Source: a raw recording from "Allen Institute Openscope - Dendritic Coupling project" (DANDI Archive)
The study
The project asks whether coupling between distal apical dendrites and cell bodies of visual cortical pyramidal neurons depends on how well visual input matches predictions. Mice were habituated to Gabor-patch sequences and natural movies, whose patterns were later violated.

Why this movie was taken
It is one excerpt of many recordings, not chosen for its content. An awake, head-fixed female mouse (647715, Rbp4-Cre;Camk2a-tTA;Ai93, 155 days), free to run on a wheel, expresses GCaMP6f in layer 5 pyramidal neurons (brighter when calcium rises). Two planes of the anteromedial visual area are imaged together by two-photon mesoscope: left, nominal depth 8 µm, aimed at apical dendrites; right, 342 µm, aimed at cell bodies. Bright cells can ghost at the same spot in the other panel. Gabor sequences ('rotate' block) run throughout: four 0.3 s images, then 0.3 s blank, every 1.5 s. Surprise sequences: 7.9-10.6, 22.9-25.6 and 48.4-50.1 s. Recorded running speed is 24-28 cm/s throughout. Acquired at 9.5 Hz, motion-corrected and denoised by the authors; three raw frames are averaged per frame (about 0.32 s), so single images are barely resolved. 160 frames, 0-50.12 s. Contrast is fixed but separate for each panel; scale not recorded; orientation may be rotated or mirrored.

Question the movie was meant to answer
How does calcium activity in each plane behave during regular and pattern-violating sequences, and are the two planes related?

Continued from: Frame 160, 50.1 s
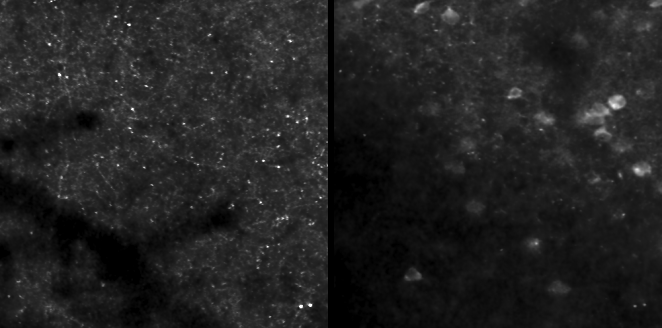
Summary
Layer 5 pyramidal neurons of the anteromedial visual area probably combined local and feedforward input near the soma with feedback onto apical tufts, and fired when their own mix of inputs reached threshold. GCaMP6f showed sparse, staggered bursts in a running mouse. The compact neuron beside the cluster was active most often, with strong rises near 1.6, 3.8, 8.8, 13.6, 17.3, 21.1, 24.0, 26.5, 30.3, 33.1, 36.6, 38.5, 40.7 and 46.3 s and more between 26 and 35 s. The far-end cluster cell sometimes joined it (3.2-3.8, 13.2-13.6, 17.3, 23.6, 27.1, 36.3-36.6 s) but also fired alone, so any shared input was intermittent. The soma far below the cluster fired at 1.6, 9.1, 17.7, 19.5, 22.1, 28.4, 35.9 and 40.7 s. A deep neurite, an in-line spot and a faint soma lit up together at 6.3 and 9.8 s. Strong tuft-plane events were rarer: branches at 8.5, 31.2, 35.0, 47.9 and 48.5 s, groups of puncta at 12.6, 23.6 and 45.7 s, and a partial repeat of the first branch at 49.5 s. Most were near baseline within about a second, suggesting brief calcium entry. Deep somata were quietest at about 41.3-42.3 s.

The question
The movie answers this partly. Both planes showed sparse, mostly asynchronous transients, with no obvious population response to either sequence type; each plane's mean brightness differed by less than 1% between regular and surprise periods. Deep bursts occurred in both (13.6, 17.3, 26.5, 38.5 s regular; 8.8, 24.0 s surprise), and rises near 23 s began before the probable replaced image. Tuft-plane events also occurred in both. Three short surprise periods are too few to measure a difference.

The planes were related for at least two candidate pairs. One superficial punctum rose with the soma far below the cluster, clearly at 1.6, 22.1 and 28.4 s, weakly at 9.1, 19.5 and 35.9 s and not at 40.7 s (correlation 0.76; time-shifted traces seldom exceed 0.48 anywhere in the tuft plane). One superficial branch rose with a blurred soma at the deep plane's edge at 8.5 and 49.5 s. Neither pair lies at opposite positions, so ghosting does not explain them, unlike the soma-shaped patch opposite the compact cell. Tight but asymmetric coupling is known from V1, where about 40% of somatic events fade on the way to the tuft (PMC6974354). No tuft was traced to its soma, so coupling is suggested rather than shown, and its dependence on prediction cannot be judged.

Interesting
1. The far-below soma and its superficial punctum matched repeatedly, with the punctum fading first. A tuft branch invaded by stronger bursts would explain both the matches and the weak or absent rises. Confidence is moderate; an axonal bouton or a co-active cell would look alike. A z-stack tracing the process, and comparing the size of somatic events with punctum events over the session, would separate these.

2. The superficial branch and the edge soma were active together at 8.5-8.8 and 49.5-50.1 s, both within surprise sequences. The first began before the probable replaced image and the second after it, so a surprise response is unproven. Confidence in one neuron is moderate to low, from two events. Aligning all their events in the session to the replaced image, after tracing, would test both ideas.

3. The branch at 35.0 s had the strongest tuft-plane event, with only a faint, blurred deep glow rising alongside and no focused soma. This could be a dendritic spike, or invasion by spikes from a soma out of focus. The event is clear, its origin uncertain. Imaging the branch and its own soma in focus, faster, would show which starts first.

4. The compact and far-end cells were active close together several times while cells between them stayed steady. Selective, intermittent shared input could explain this, but their correlation is weak (0.24, slightly above time-shifted traces), so confidence is low. Cross-correlation over the whole session, then paired recordings, would test it.

